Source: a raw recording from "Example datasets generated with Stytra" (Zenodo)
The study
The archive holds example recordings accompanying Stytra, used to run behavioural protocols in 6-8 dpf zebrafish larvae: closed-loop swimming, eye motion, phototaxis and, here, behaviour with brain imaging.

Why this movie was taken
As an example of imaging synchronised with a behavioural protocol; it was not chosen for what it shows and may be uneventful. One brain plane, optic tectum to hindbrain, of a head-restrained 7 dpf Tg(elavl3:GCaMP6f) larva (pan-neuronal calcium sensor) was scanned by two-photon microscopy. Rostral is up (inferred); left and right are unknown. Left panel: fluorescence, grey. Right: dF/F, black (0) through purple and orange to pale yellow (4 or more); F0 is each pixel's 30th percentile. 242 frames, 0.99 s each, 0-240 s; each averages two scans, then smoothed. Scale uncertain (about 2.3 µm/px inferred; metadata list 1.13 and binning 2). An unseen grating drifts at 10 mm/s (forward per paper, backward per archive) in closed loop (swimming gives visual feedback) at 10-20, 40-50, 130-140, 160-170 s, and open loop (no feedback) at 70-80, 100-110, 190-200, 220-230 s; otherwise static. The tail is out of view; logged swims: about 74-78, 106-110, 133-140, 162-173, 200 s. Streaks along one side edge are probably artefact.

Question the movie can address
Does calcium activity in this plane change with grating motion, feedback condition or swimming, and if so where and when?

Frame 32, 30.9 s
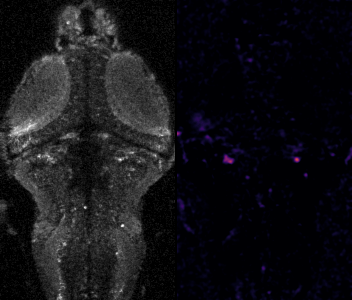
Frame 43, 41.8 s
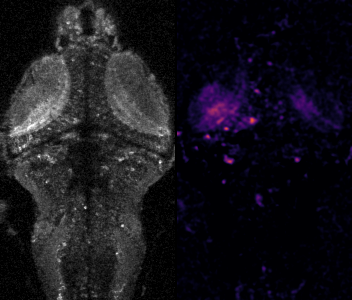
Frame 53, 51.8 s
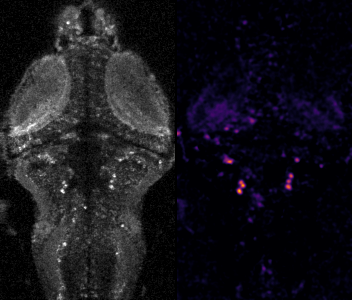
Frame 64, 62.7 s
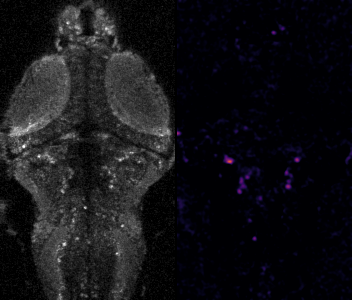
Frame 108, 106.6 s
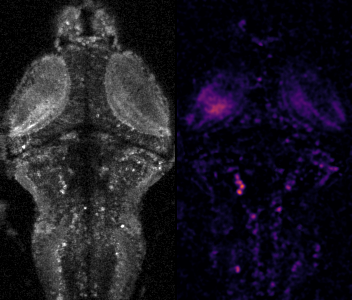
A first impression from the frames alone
The first swim ends in a caudal surge that uses a different spatial pattern from later swims. Seen: at 81.7 s, after the logged swim (74-78 s), broad lateral caudal territory and many scattered cells are intensely bright. In the swims at 109.5, 136.4 and 171.3 s the two medial columns dominate, and lateral caudal neuropil is much weaker although two of those swims were longer. By 88.6 s caudal medial cells remain bright. Inference: this looks like a second motor mode or a strong sensory and arousal reaction, such as a struggle, rather than a stronger version of the same swim. Scan jitter and a coincident plane shift complicate the comparison, but a shift alone would not make tissue flare and fade over about 15 s.

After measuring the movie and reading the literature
First swim ends in a distinct hindbrain surge
At the end of its first recorded swim, this one young zebrafish briefly lit up a broad part of the back of its brain that its three later long swims barely used, just as the brain was tugged out of place; a single violent struggle would explain it, but the tail was not available to check.

What caused this event cannot be tested here: the tail trace, a reference label, plane depth and other fish are all missing. What can be seen is one event, in one of four sizeable swims.

During the first swim, in an open-loop trial, the hindbrain begins much as in later swims: medial columns, a rostral cluster and edge cells brighten gradually, and by frame 78 the caudal pattern correlates 0.80 with swim 3. In frame 79 (77.7 s) something else starts. Within two frames lateral caudal tissue on both sides climbs from dF/F about 0.8 to about 3, and the caudal area above dF/F 1 goes from 22% to 83%, against at most 27% elsewhere. Similarity to swim 3 drops to 0.15, and stays at 0.25-0.34 in frames 82-84, while swims 2-4 resemble each other at 0.96-0.98. So the observation stands, with an earlier onset than stated.

'A different pattern' needs narrowing. The surge adds tissue; it does not replace the swim cells. Of peaks chosen from later swims, only 8 of 48 (3 of 48 in frames 82-84) are twofold stronger in the surge, and 3 to 6 are twofold weaker. Edge cells and one rostral cluster also exceed later swims, so some general gain is present, although the medial columns are no brighter.

Frame 79 also holds the only large tissue displacement: about 2 px caudally against 0.8 px the other way at the front, nearly recovered two frames later. In-plane shift cannot make the light: shifted resting images reach at most about 0.2 against 0.75, and the glow fades at about the rate of other swim signals. Averaging of two scans blurs frames 79-80, and a brief depth shift is not excluded. The displacement is therefore independent evidence of a forceful event. My reading, about 70%, is one struggle or escape-like movement. Motor command, sensory feedback and an outside jolt are not separated. The other three open-loop trials lack the surge.

Two near-symmetric medial caudal clusters, described as remaining bright, in fact dim and rise anew about 10 s after the surge. Rostral and edge swim cells show little matching drive; upper medial columns show some. No bilateral equivalent followed the three later swims, but one event cannot tie it to a struggle.

The Stytra text read reports only that caudal regions follow swimming; Fig 9 was not viewable. The nearest paper opened, Severi 2018, maps a medial swim stripe and excluded struggles. That motor modes recruit different hindbrain cells is known in kind. What is left is one example of a broad caudal response in an event that others discard.

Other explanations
1. Displacement or plane shift produces the whole signal: under 5%. Raw lateral fluorescence rose from 0.141 to 0.752 (L) and 0.114 to 0.566 (R); the best rigid 5 px shift of the quiet image gives 0.159/0.131, a local-maximum bound 0.21/0.17. Not excluded: a Z shift exposing other tissue during frames 79-80, or small lasting offsets (front-of-brain texture correlation falls to 0.74 and recovers to 0.88 by frame 82).
2. A stronger version of the same swim, with a recruitment threshold at very high vigour: about 15%. For: edge cells and right rostral cluster also exceed later swims. Against: medial columns and rostral lateral band do not, and pattern correlation falls to 0.15. Needs tail kinematics.
3. External jolt, touch or arousal with a secondary neural response: about 10%. The displacement cannot tell an outside push from the fish's own pull.
4. Missing visual feedback as sole cause: under 5%. No surge in the other 3 open-loop trials (a check lists no comparable drive), though the fish swam at length in only one of them.
5. Seizure or damage: unlikely; swims 2-4 afterwards are stereotyped (0.96-0.98).

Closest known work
Nearest opened: PMC6134141 (Severi 2018; passages). Same preparation type (HuC:GCaMP5G, restrained, optomotor); swim-locked activity in a medial glycinergic/engrailed1b stripe, resembling the medial columns here. Obvious struggles occurred but were excluded, so there is no struggle map. Left as new here: one example of the caudal lateral response in such an excluded kind of event, if it was a struggle.
PMC10545542 (passages): separates forward swims from escape/struggle by tail amplitude and frequency; medial caudal medullary V2a cells encode forward swimming. I saw no pan-neuronal struggle map in the passages read.
PMC7618495 (Lau 2025; passages): swim-type-specific reticulospinal modules, the general principle; escapes poorly represented.
PMC12393609 (preprint; passages): struggles are common in head-fixed two-photon imaging; compares dopamine-deficient with control fish, not struggle with swim maps in the parts read.
PMC12889612 (passages): open-loop futility states; context only.
Other searches gave no closer match by title and opening.

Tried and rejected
Colour map checked: inferno fits, magma and plasma do not. Rigid-shift and local-maximum simulations cannot reproduce the brightness. Saturation at dF/F 4 affects about 1% of pixels in frame 80 and would understate the surge. Texture correlation falls in every swim, so it is weak evidence about focus. My first cell count (32 surge-preferring against 2) was biased by choosing peaks over all frames; repeated with swim-defined peaks it shows addition rather than replacement, so 'a different set of cells instead of the swim set' is rejected. Subtracting the decayed frame-78 pattern leaves surge drive uncorrelated with swim 3 (-0.20 to 0.11), but this assumes one decay constant. Late clusters as slow decay: rejected, they rise again. Late clusters as an unlogged ordinary swim: little drive in rostral and edge swim cells, but modest medial drive, so not fully excluded. PROCESSING: averaging two 0.495 s scans blurs motion in frames 79-80 and hides order within about 1 s; smoothing of 1.2 px spreads cells slightly; the 30th-percentile F0 inflates dim pixels equally in all swims. None explains a fivefold raw rise in one swim only.

